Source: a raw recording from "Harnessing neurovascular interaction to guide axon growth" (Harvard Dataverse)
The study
The authors grow microvessels from human brain endothelial cells (hCMEC/D3, unlabelled) and GFP-labelled human brain pericytes in a collagen/hyaluronan gel, for use in spinal cord injury work. This assay tests vessel barrier function; no neurons or axons are described in it.

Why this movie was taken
It is one of many stage positions recorded while 4-kDa FITC-dextran was perfused through the gel, outside the vessels, with or without thrombin. This file is read as static culture (grown without flow), with no thrombin named; day 5 per the paper. Fields from one device may overlap, and a field need not contain a lumen. Grey is 488 nm fluorescence: GFP and dextran share the channel, so they cannot be separated by colour. Single confocal plane, 0.82 µm/pixel, 72 frames, 60 s apart: frames 1-60 cover 0-59.0 min; after a pause, frames 61-72 cover 65.4-76.4 min. Time 0 is frame 1; perfusion onset and pump rate are unrecorded. Smoothed, shrunk, fixed contrast, gamma 0.7; not registered, so gel or focus drift can shift cells or take them out of the plane. Abrupt view changes and horizontal seams are artefacts.

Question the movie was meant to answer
How does the fluorescence change over time across the field, and how does any signal inside microvessel lumens compare with that outside?

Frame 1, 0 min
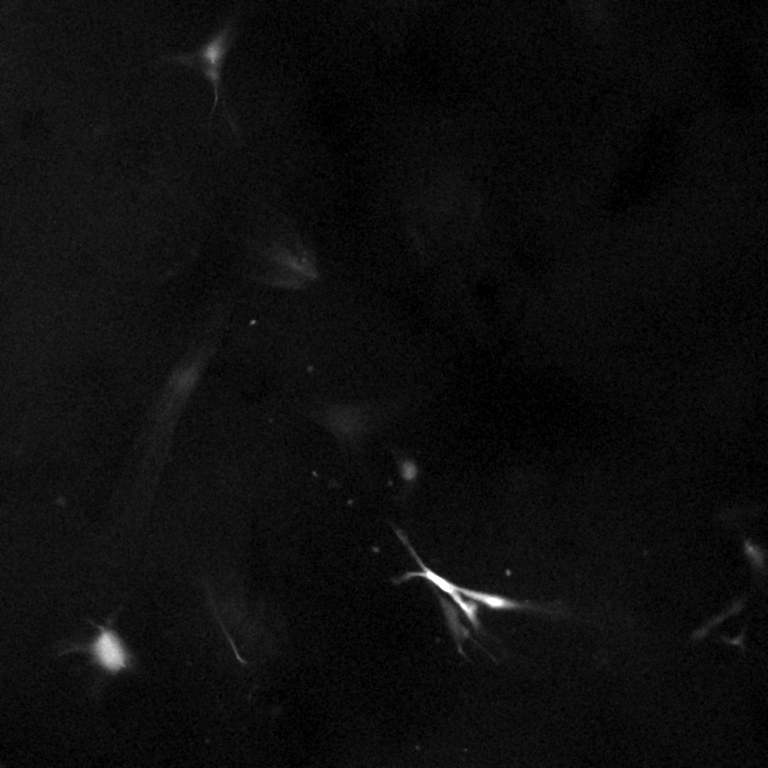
This gel holds two kinds of human brain cell. Unlabelled hCMEC/D3 endothelial cells can assemble into tubes whose tight junctions limit leakage between cells, while GFP-expressing pericytes extend processes through the collagen/hyaluronan matrix and, in brain capillaries, wrap the endothelium and help stabilise its barrier. The assay reverses the usual leak test: 4-kDa FITC-dextran arrives from outside the vessels. A molecule this small should diffuse readily through the hydrated matrix, so a sealed vessel should stand out as a dark lumen in a brightening gel, and a leaky one should fill.

At this moment the gel carries little detectable tracer, as the matrix between cells is nearly black. It is marginally lighter on the left, which could be early dextran, out-of-focus GFP or uneven illumination. The distinct signal is therefore most likely pericyte GFP: one intensely bright, branched cell, a rounded cell with short processes, and several spread or spindle-shaped cells that are dimmer, either through lower expression or because they lie partly outside the confocal plane. The branching suggests pericytes engaged with matrix, but vessel contact cannot be judged. A faint darker streak at upper right might be an unlabelled structure, but no walled lumen is identifiable, so barrier function cannot yet be read.

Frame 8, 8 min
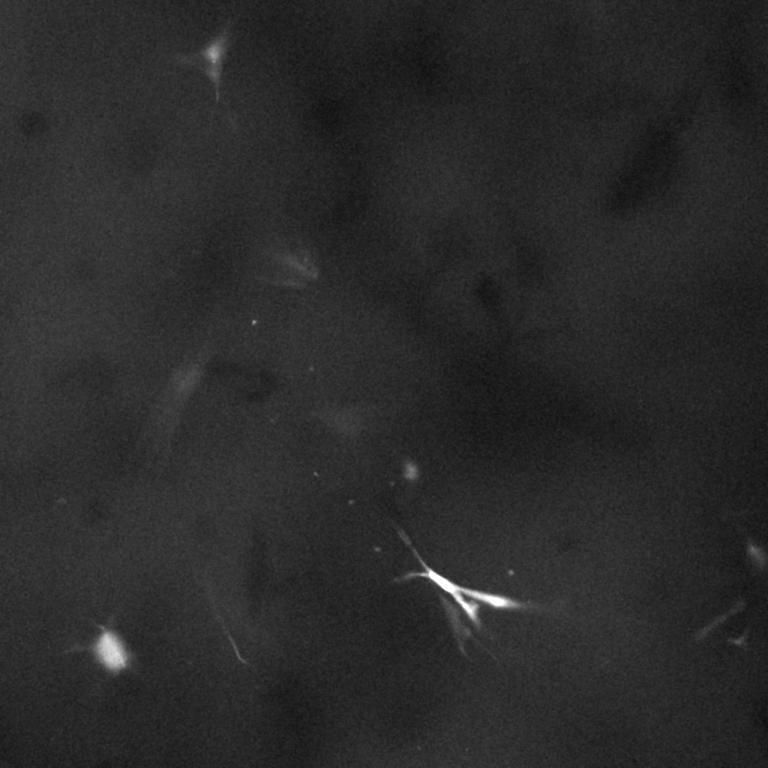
FITC-dextran is now entering the matrix throughout the field. The space between cells brightens steadily, slightly at first and more clearly from about 4 min, staying somewhat brighter on the left. That suggests supply from that side, though uneven illumination could contribute. Such a smooth rise without a sharp front fits a small tracer spreading through a porous, hydrated gel by diffusion, perhaps with slow flow.

The tracer now reveals what excludes it. The streak at upper right has become a distinct elongated dark body, supporting the earlier suspicion of an unlabelled structure, and smaller dark patches appear near the centre and beside the long spindle-shaped pericyte. These could be hCMEC/D3 cell bodies, whose membranes exclude dextran, or sections through unfilled vessels. Without a resolved wall, exclusion alone does not demonstrate a sealed lumen.

The pericytes hold their positions and branching. The dimmer ones fade mainly because the surrounding tracer reduces their contrast, so this need not mean retraction.

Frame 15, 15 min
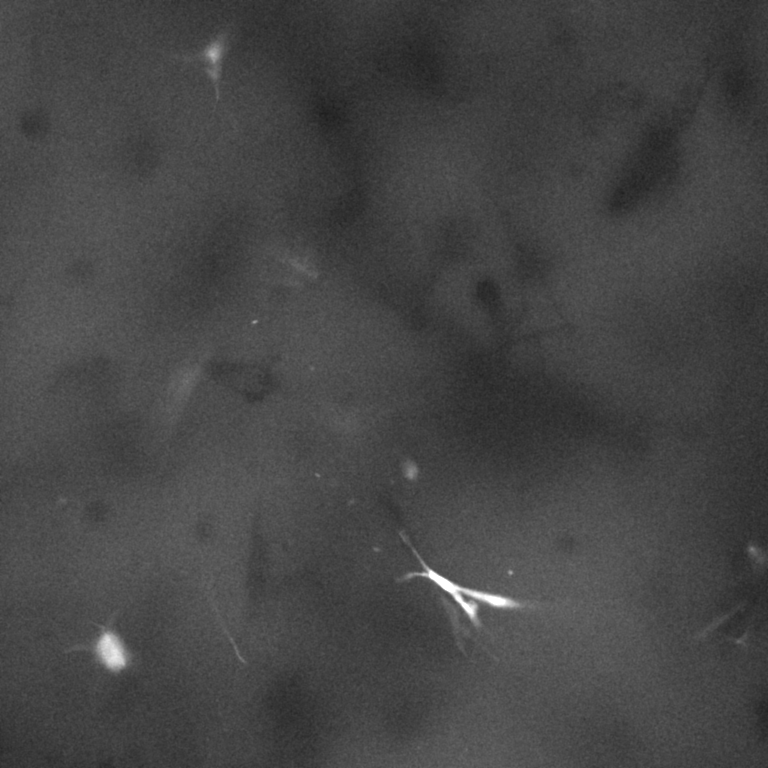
FITC-dextran is now loading the matrix at its fastest so far: the mean signal about doubles between 7 and 14 min, still with no sharp front. Gel around and to the right of the branched pericyte now nearly matches the left side, so the early left bias is evening out, as expected if diffusion or flow carries tracer across the field. The far right edge is dimmer, at about 0.6 of the brightest gel, but it gains in proportion, so tracer is present there at a lower level rather than arriving late.

The unlabelled cells stand out more as the gel brightens around them. The elongated body at upper right has a thin extension, and a compact body near the centre has fine dark processes, so both are probably hCMEC/D3 cells or short cords excluding dextran. The broad, blurred dark band between upper centre and right may be a vessel or cells outside the plane. Beside the spindle-shaped pericyte, dark edges partly enclose a lighter interior: perhaps a small tracer-accessible lumen, but equally a curved cell with gel in its fold. Barrier function remains unresolved.

The pericytes stay in place, and the dimmer ones lose further contrast against the tracer.

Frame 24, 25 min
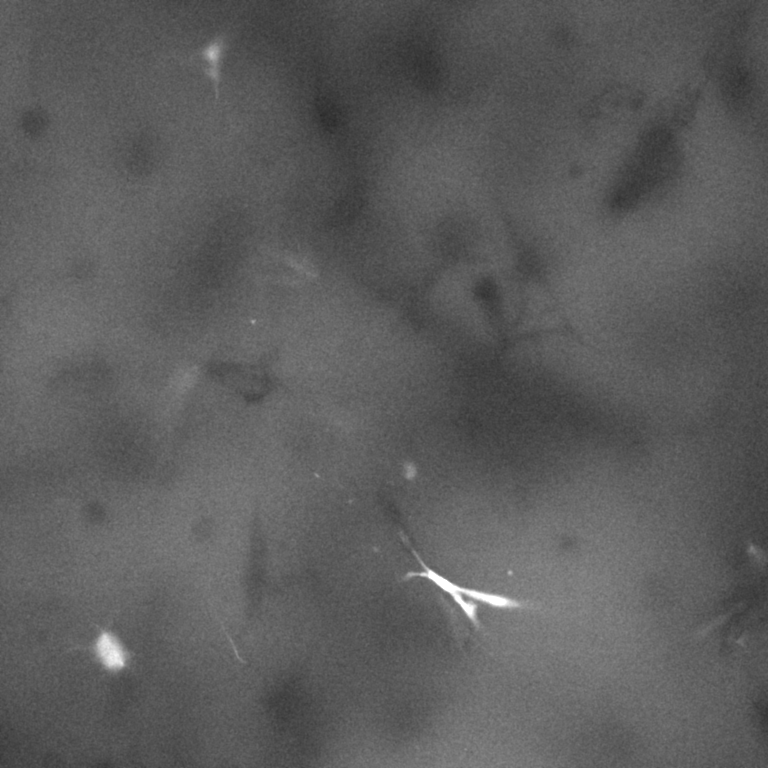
FITC-dextran keeps loading the matrix: the mean signal rises by about half over these nine minutes, more slowly than before but with no plateau. Gel to the lower right of the branched pericyte is now at least as bright as the left side. The left, which brightened first, is also slowing first, so this reversal in level does not argue against supply from the left; it may show that the lower-right gel holds more accessible tracer in this plane. The far right edge stays near 0.6 of the brightest gel while gaining in step.

Tracer-excluding cells gain contrast. A loose arc of small dark patches emerges beside the elongated upper-right body, and dark strands appear among the dim pericyte processes at the right edge. Another dark body lies against the branched pericyte's upper tip. These are probably hCMEC/D3 cells near pericytes, but one plane cannot prove contact.

The enclosed pocket beside the spindle-shaped pericyte brightens in step with the gel but stays near 0.8 of its level, lighter than its rim (about 0.65). The solid-looking elongated body also brightens in step, at about half of gel level. Blurred light from above and below can produce such constant fractions, so the pocket's rise does not by itself show tracer entering a space. The broad dark band behaves alike, near 0.6 of the brightest gel, and gives no evidence of leakage.

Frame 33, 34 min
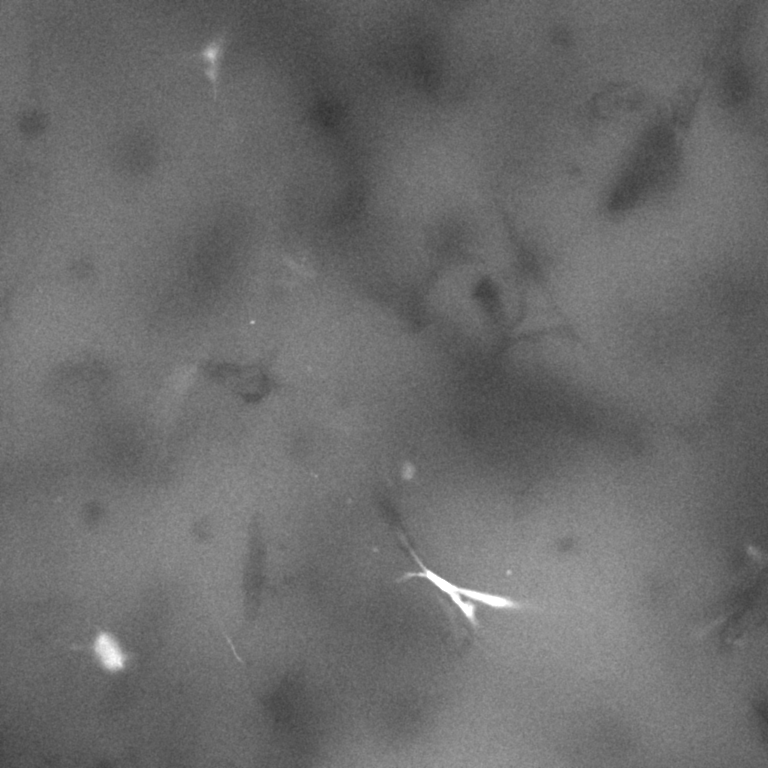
FITC-dextran keeps loading the matrix, by about a quarter over these nine minutes, with the rate falling but no plateau. The gel to the lower right of the branched pericyte is the brightest region. The far right edge remains dimmer in a fixed proportion, so the difference is not a delay in supply.

The elongated upper-right body remains dark relative to the gel after half an hour, holding about half of its level. A compartment slowly filling with tracer would close that gap, so the steady fraction fits an intact cell or compact hCMEC/D3 cord seen through some blurred light. The body is about 85 µm long and 35 µm wide, large for one cell, so a cord or an unfilled vessel segment is possible. The patches beside it form a thin dark arc around smaller dark spots, with the space between at about 0.9 of gel level: a curved cell or endothelial process are both possible, but no closed wall is seen.

The compact central cell keeps its short stalk and fine processes, which gain contrast without changing course. The branched pericyte's lower fan of fine processes is fading toward gel level, because each process displaces tracer as well as carrying GFP; this is not retraction. The pocket beside the spindle-shaped pericyte holds near 0.8 of gel level. No sealed lumen is identifiable, and the pericytes keep their shape.

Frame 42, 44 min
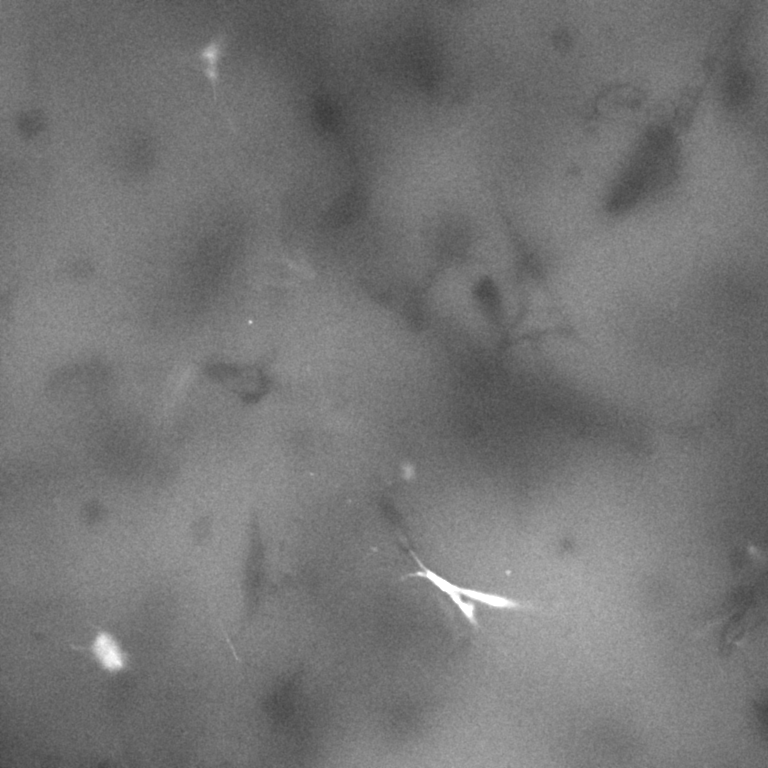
FITC-dextran is still accumulating after about 41 min, so the matrix has not reached equilibrium with its supply. The gain over these nine minutes is about 13%, half that of the previous interval. The far right edge and the broad dark band stay near 0.6 of the brightest gel, rising in step with it.

Pericyte processes now show both of their effects on the signal. The branched cell's lower fan, clearly brighter than the nearly empty gel at the start, has faded to the same level as the gel: its weak GFP is offset by the dextran it displaces. A thin GFP core persists in the upper process, with darker rims on both sides and a dark body beyond its tip. The rims could be tracer-excluding parts of the same cell, or an unlabelled cell along which the process lies.

The compact central cell keeps its stalk and branched dark processes, which favours a branched unlabelled cell, probably hCMEC/D3, over a thin-walled space. The elongated upper-right body still excludes tracer, consistent with intact membranes. The space within the adjacent arc stays near 0.9 of gel level and the pocket near the spindle-shaped pericyte near 0.8; neither is tracer-free or changing in proportion, and whether either is a lumen is unresolved. The brightest pericytes keep their positions and shape.

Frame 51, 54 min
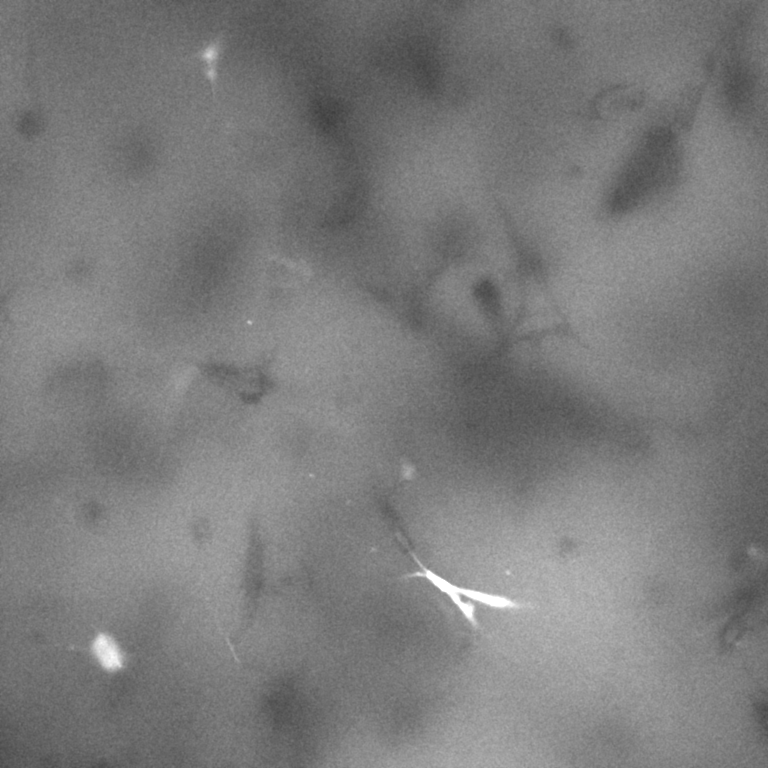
FITC-dextran is still loading the matrix, by about 8% over these nine minutes, so the rate is falling but no plateau is established. The far right edge and the broad dark band keep their fixed proportion to the brightest gel; the uneven pattern is stable and is not closing with time.

The faintest pericyte processes have now crossed from brighter to darker than the gel: the branched cell's lower fan, and part of the dim processes at the right edge. Bleaching alone could not take a process below gel level, so these cells must exclude dextran, and a dark strand in this field is not necessarily endothelial.

The elongated upper-right body remains dark, consistent with cells whose membranes still exclude dextran. The structure beside it is still an open arc with dark spots inside. The fine dark strand between the streak near the compact central cell and that cell's processes keeps its course, suggesting a small, stable network of unlabelled cells. The pocket's rim and interior hold the same fractions of gel level, so neither filling nor emptying is detected. The brightest pericytes hold their shape, and no sealed lumen can be identified.

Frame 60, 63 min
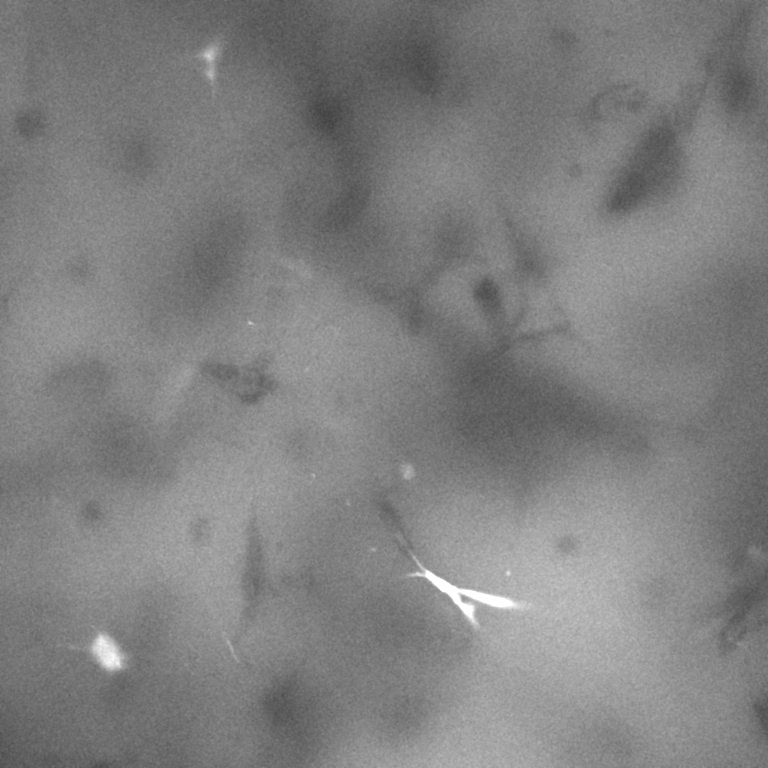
FITC-dextran in the matrix is still rising at about 59 min, by roughly 5% over these nine minutes or about 0.6% per minute. Loading has slowed steadily, as expected when a matrix approaches the concentration of its supply, but it has not levelled off. The far right edge and broad dark band remain dimmer in the same proportion, so local differences in accessible space, or material outside this plane, are more likely than late delivery.

The unlabelled cells show no convincing remodelling. The arc near the elongated upper-right body and the branched processes of the compact central cell keep their form. The pocket near the spindle-shaped pericyte holds a dark rim and an interior near three-quarters of gel level.

The elongated body still excludes tracer, as intact cells would. The branched pericyte keeps its shape, its upper process aligned with a dark body, which suggests contact without proving it. No sealed lumen is identifiable.

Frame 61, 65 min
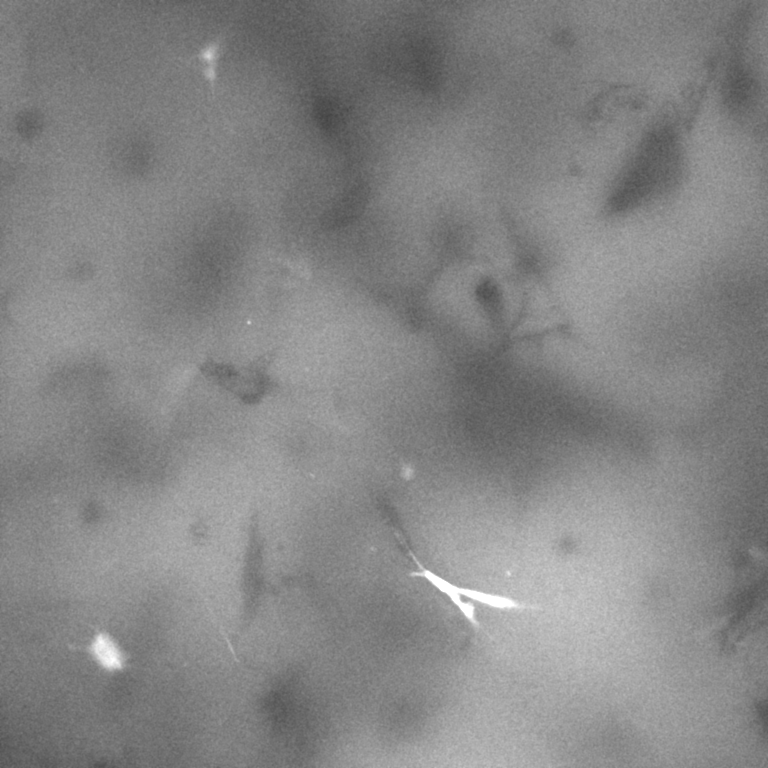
FITC-dextran signal is about 6% higher after the recording pause, from about 59 to 65.4 min. That averages nearly 1% per minute, faster than the 0.6% per minute just before it, so the gain does not simply continue the slowing approach to a plateau. Delivery may have changed during the pause, or imaging conditions may have; a uniform step would fit either, and the gap hides the course between. The far right edge and the broad dark band rise by similar proportions.

The branched pericyte keeps its shape. Its tips and the thread-like process nearer the rounded cell look slightly longer, but their faint ends come and go between neighbouring minutes against the bright gel, so visibility or focus is likelier than outgrowth. The pocket keeps its rim and an interior near three-quarters of gel level, which fits a folded cell at least as well as an enclosed lumen. The elongated body still excludes tracer, at about half of gel level, consistent with intact membranes, and no sealed lumen is identifiable.

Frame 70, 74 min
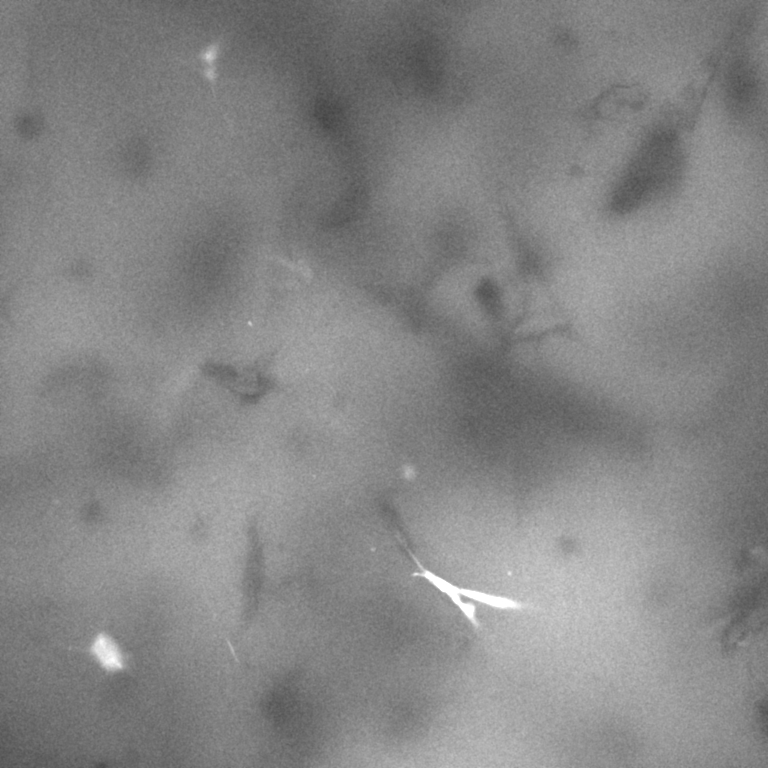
FITC-dextran signal in the matrix has been level since the pause: the mean changes by less than 1% over these nine minutes, with the left side slipping by about 2% and the brightest gel gaining a little. It was still climbing before the break, so loading seems to have ended abruptly and not by a gradual approach to balance. A change in perfusion or recording at the pause could explain this, so a true balance of delivery and loss is not established. The far right edge and the broad dark band stay darker in the same proportion as before.

The elongated upper-right body still excludes tracer after more than an hour, as intact cells would. The arc beside it keeps its form. The pocket near the spindle-shaped pericyte is briefly distorted at about 73 min by a jump during scanning and then recovers, so this is not a change in the cell; its interior remains near three-quarters of gel level. Neither is established as a vessel, so this field shows matrix loading and cell exclusion but cannot measure barrier function.

The thread-like process and branched pericyte's fine tips look shorter again, supporting a change in visibility over outgrowth.

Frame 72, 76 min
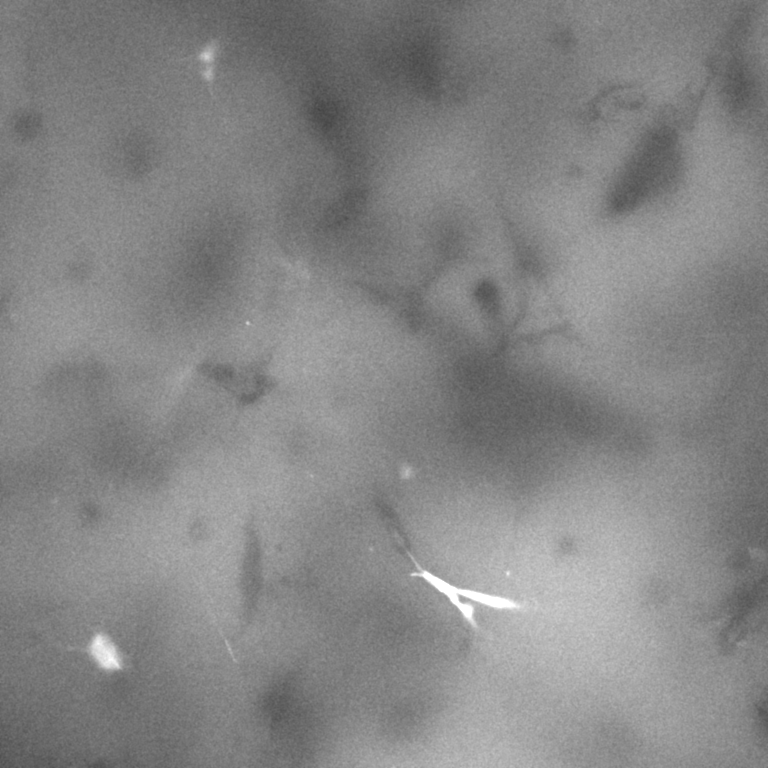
FITC-dextran in the matrix stays level over these last two minutes, with the far right edge and the broad dark band still darker in the same proportion. So short an interval cannot show whether delivery and loss are balanced or delivery has stopped.

The unlabelled cells still exclude tracer, most clearly the elongated upper-right body, at about half of gel level. The arc beside it is unchanged. The pocket near the spindle-shaped pericyte also keeps its form, and its interior stays near three-quarters of gel level, between the rim and the open gel. It therefore neither fills nor empties; a partly blurred fold in a cell would look like this, and so would a small space crossing the plane at an angle.

The thread-like process near the rounded pericyte lengthens again as the whole field shifts by a micrometre or two, supporting movement or refocusing over growth. The branched pericyte's upper process still leads into a narrow dark body, perhaps an unlabelled cell it follows. With no lumen identified, the inside-outside comparison remains unanswered here.

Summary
The gel is an open, hydrated matrix that lets 4-kDa FITC-dextran spread between cells, while intact cell membranes keep it out. Endothelial junctions would add a second barrier around any closed vessel. At 0 min the matrix was nearly black and the signal was mainly pericyte GFP. Tracer entered within minutes without a sharp front, fastest at about 7–14 min, and then slowed steadily while still rising by about 0.6% per minute at 59 min. The left side reached half its level about 3 min before the right. For a tracer with a diffusion coefficient near 135 µm²/s in solution, and slightly lower in collagen gel (PMC3842966), crossing this roughly 630-µm field by diffusion alone would take tens of minutes, so flow or supply from outside the plane probably helped. Signal stepped up by 6% across the recording pause and was flat from 65 to 76 min. Two other fields of the same series did the same, so a change in perfusion or imaging at the pause is likelier than a gradual arrival at balance. The field stayed uneven in fixed proportions: brightest to the lower right of the branched pericyte, and near 0.6 of that level at the far right edge and in the broad central band. The brightest pericytes kept their main shape, and changes in fine processes could not be separated from loss of contrast or refocusing.

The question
The movie answers this partly. Fluorescence outside cells rose across the whole field from 0 to about 65 min, then was level to 76 min, with lasting regional differences; the frames at 0, 23, 41, 59, 65 and 76 min show this. The lumen comparison is not answered, because no frame shows a clearly walled lumen. The elongated body, about 85 by 35 µm, held about half of gel level from 14 to 76 min, with no sign of slow filling, but a solid cell or cord would do the same. The pocket's interior held near 0.75–0.8 of gel level and the space within the arc about 0.9. Constant fractions like these can arise from blurred light, so they show neither a seal nor a leak. Barrier function, and any effect of static culture on it, cannot be judged from this field.

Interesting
First, weakly GFP-positive processes turn from brighter to darker than the gel: the branched pericyte's lower fan at about 41 min, and part of the right-edge processes by about 50 min. Some "unlabelled" bodies may therefore be dim pericytes. The dark body beyond the branched cell's upper tip is different: it was dark, with no GFP visible in it, from the first minutes, and an overlapping recording at another depth shows GFP strands running along it. That makes an unlabelled neighbour plausible. Confidence is high in the reversal, moderate in the neighbour; dextran in another colour plus CD31 staining would test it.

Second, cells on the left moved about 3–4 µm leftward between 15 and 66 min, while the right side barely moved. The stretch, a little under 1%, runs only left to right, the axis along which tracer arrived, and also appears in two other fields. This suggests gel strain or swelling, perhaps from perfusion, although a slow change in scanning could mimic it. Confidence is low to moderate; embedded beads tracked in z-stacks, with and without flow, would test it.

Third, the dark band and the far right edge brightened in step with the rest, so they are not supplied late. The right-edge region is also dim where an overlapping recording places it away from that side of the image, which argues against uneven illumination. Cells or a vessel just outside the plane, or denser gel, remain possible. Confidence in persistence is high, in cause low; z-stacks, endothelial staining and local photobleaching recovery would separate these.

